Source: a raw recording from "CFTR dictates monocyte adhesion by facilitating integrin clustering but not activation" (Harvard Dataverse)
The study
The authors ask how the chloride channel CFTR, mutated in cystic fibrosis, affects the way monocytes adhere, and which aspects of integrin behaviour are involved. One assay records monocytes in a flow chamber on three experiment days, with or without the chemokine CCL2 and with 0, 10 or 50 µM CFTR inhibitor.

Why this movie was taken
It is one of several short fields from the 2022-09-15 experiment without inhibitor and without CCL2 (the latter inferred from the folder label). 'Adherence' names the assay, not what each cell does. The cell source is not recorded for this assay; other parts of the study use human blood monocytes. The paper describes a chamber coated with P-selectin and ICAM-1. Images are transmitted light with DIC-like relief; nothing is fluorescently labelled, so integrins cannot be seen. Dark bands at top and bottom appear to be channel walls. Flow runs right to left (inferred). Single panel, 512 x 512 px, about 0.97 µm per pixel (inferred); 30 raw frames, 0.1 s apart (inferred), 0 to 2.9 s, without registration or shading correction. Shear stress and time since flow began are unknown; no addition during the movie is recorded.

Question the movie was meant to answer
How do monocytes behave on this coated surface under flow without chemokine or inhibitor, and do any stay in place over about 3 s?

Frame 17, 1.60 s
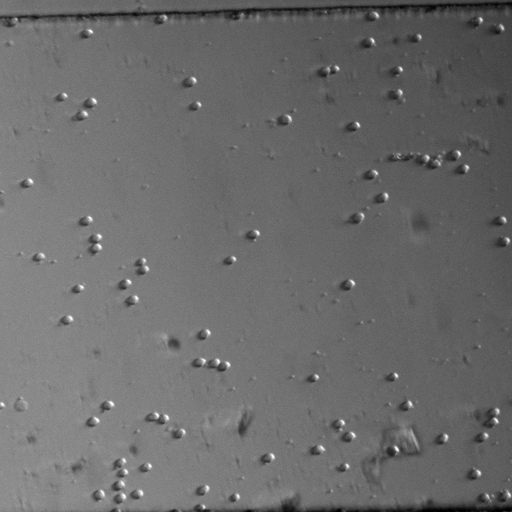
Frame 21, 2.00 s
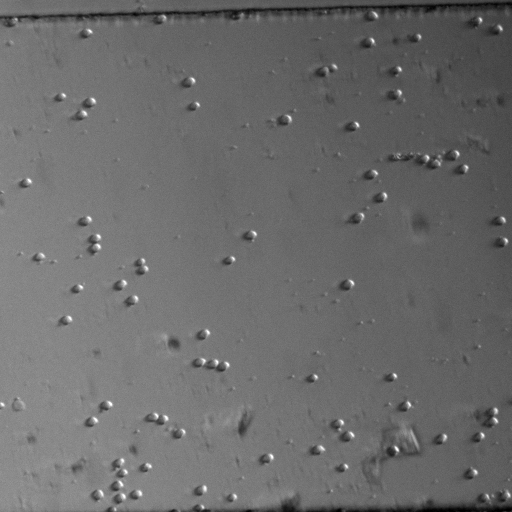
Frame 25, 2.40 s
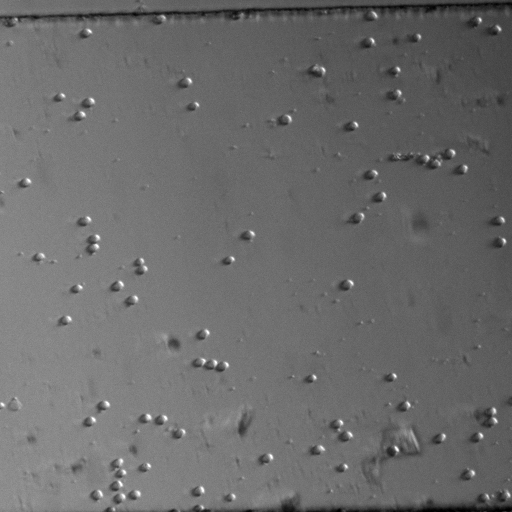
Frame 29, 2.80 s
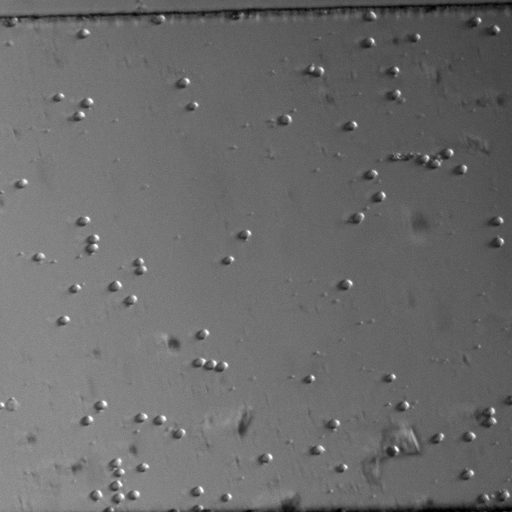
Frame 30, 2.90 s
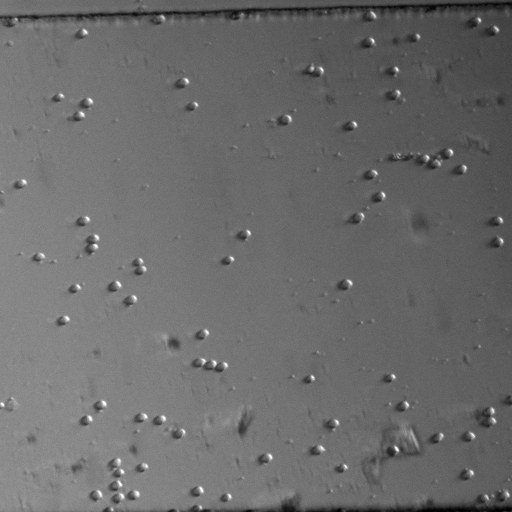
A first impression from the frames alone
The lost monocyte acts as a built-in shear gauge for a movie whose shear stress is unknown. Seen: after letting go between 2.4 and 2.5 s the cell leaves streaks about 70 then 160 µm long and reaches the downstream edge by 2.7 s, roughly 1.6 mm/s. Established: a free sphere almost touching a wall travels at about 0.5-0.75 of shear rate times its radius. Inference: a radius near 6 µm gives a shear rate of about 350-550 per second, or about 0.25-0.55 Pa (2.5-5.5 dyn/cm2) in a water-like medium. This is an upper limit if the cell lifted off the wall. It would place the 2-5 µm/s creeping and the eleven holds under real vascular-range shear, so they would not be near-still sedimentation. A 160 µm streak per 0.1 s frame also suggests that exposure fills nearly the whole frame, so the first 70 µm streak would date release to about 40-50 ms before that exposure ended.

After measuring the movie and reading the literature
A detached cell only roughly gauges the flow
One white blood cell lets go of the chamber floor and is swept away at about 1.6 mm per second, which shows that the slowly creeping cells around it sit in real flow, but the shear value it gives is uncertain by about a factor of four.

No record of pump rate, chamber height, camera timing or cell height could be read, so the shear value cannot be calibrated. What follows is one release in this movie, two in five sister movies, and six unbound cells fitted in three of them.

A monocyte beside a neighbour near the lower channel wall creeps at about 2.6 µm/s and then lets go. Three streaks joined end to end follow it out of view: about 70 px in frame 26, 157 px in frame 27, the rest in frame 28. It travels at about 1.6 mm/s, given the inferred pixel size and frame interval. The first reader saw this correctly. Near-gapless joins in two releases also support its guess that exposure, or an equivalent averaging window, fills nearly the whole frame.

Its dating of the release fails. Had the cell waited half of frame 26, a half-strength image would remain at its old place. The residual is 4.2±0.6%; a simulation from the cell's own image gives 2.0% for no wait and 55.8% for a 55% wait. So it left at about the frame boundary, covered 70 px at about 0.7 mm/s, and then doubled its speed. The NA3 release shows no such slow start, so this is not general.

This weakens the gauge. The near-wall sphere relation is established and has been used to estimate shear rates (PMC4968475), but the gap is unknown. Cells of 12 µm with a micron gap move at about 0.9-1.0 times shear rate times radius, outside the reader's 0.5-0.75. Taking 0.7 to 1.6 mm/s, a 6 µm radius and either gap gives about 120-550 per second, or 0.1-0.55 Pa in a water-like medium. The reader's range is the upper part.

Unbound cells differ widely: 0.58-2.12 mm/s in six fitted cells, more in one other streak. One doubles its speed while passing a stuck cell. Path, probably height, changes speed without a change in shear, so one cell cannot calibrate a chamber.

What survives is ordinary: 52 of 69 tracked spots drift at 1.0-6.4 µm/s, about 90 times or more below the fitted unbound cells. The drift is limited by the surface and is not free travel in nearly still fluid. Which molecules hold the cells is untested. Neutrophils on P-selectin roll at about 5 µm/s at 6-10 dyn/cm2 (PMC4928115), a similar scale.

The dataset record gives no shear, and the source paper could not be opened; its Methods may simply state it. This is a sanity check with an established method.

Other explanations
1) The cell rose off the floor, so 1.6 mm/s overstates shear. For: speed doubles between exposures; 1 cell in NA field 5 goes from 60 to 130 px/frame as it passes a stuck cell, so speed can change without a shear change. Against: integrated contrast and streak width change little. Height was not measured. About 55% that lift contributes.
2) The slow first 0.1 s is tether or rebinding drag. For: tether breakage gives forward jumps in rolling neutrophils (PMC4928115). Against: no tether is resolvable, and the NA3 release ran at 1.1-1.2 mm/s at once. About 30%.
3) The reader's dating: release 40-50 ms before the exposure ended, already at full speed. Rejected by residual and streak darkness. Under 3%.
4) An unrelated free cell crossed as the bound cell vanished. Against: streaks join end to end from the cell's position and frame 26 conserves about 0.9 of its signal. Under 2%.
5) Recording effect. A streak could equally come from averaging several faster raw frames over 0.1 s; speed is unaffected but 'exposure' would then mean averaging window. No duplicate or spliced frames (frame differences 2.89-2.97). Median subtraction did not create the streaks; frames 26 and 28 show faint ones unsubtracted.
6) Wrong frame interval or pixel size: both inferred, all values scale with them, not testable here.

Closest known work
Nearest, opened: PMC4968475. Near-wall free spheres and cells in microchannels; theory, simulation and experiment agree on translational speed, and the text says the Goldman model has been used to estimate shear rates in vessels and to separate rolling from free cells. Same: the method. Differs: shear known in advance, mostly inert particles. Left as new: only a rough number for this one recording.
PMC4928115 (passages read): mouse neutrophils roll at 5.2 µm/s at 6-10 dyn/cm2, with jumps when a tether breaks. Same: rolling-speed scale. Differs: neutrophils, rolling continues.
PMC5013657 (passages read): P-selectin/ICAM-1 channels about 29 µm high and 300 µm wide at 6 dyn/cm2. A lead only; this channel is about 480 µm wide.
PMC3281875 (search abstract only): micro-PIV around adherent cells, uses tracers.

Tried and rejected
Dating release from streak length (rejected by simulation). One shear value from free cells (rejected: 0.58-2.12 mm/s fitted in 6 cells, up to at least 2.8 seen). Firm recapture of the NA3 cell as near-wall proof: a faint object beside a cluster in frame 29 is gone in frame 30. Assuming a 29 µm channel (geometry differs).
Measurements against my reading: residual 4.2% is above the 2.0% of a zero-dwell model, so a dwell of about 2% remains; the NA3 release shows no slow start; one CCL2-field object moves at only about 0.34 mm/s near the side wall (size and identity unsure), so 'about 90 times' holds for fitted cells only; the 11 px gap leaves up to about 7% dead time; edge errors could not be computed for 4 of 14 fits. A second fast streak in this movie (frames 14-15) is broad and out of focus and was not used. The inhibitor-field residual is contaminated by a neighbour. Streak-detector hits were not used as cell counts.

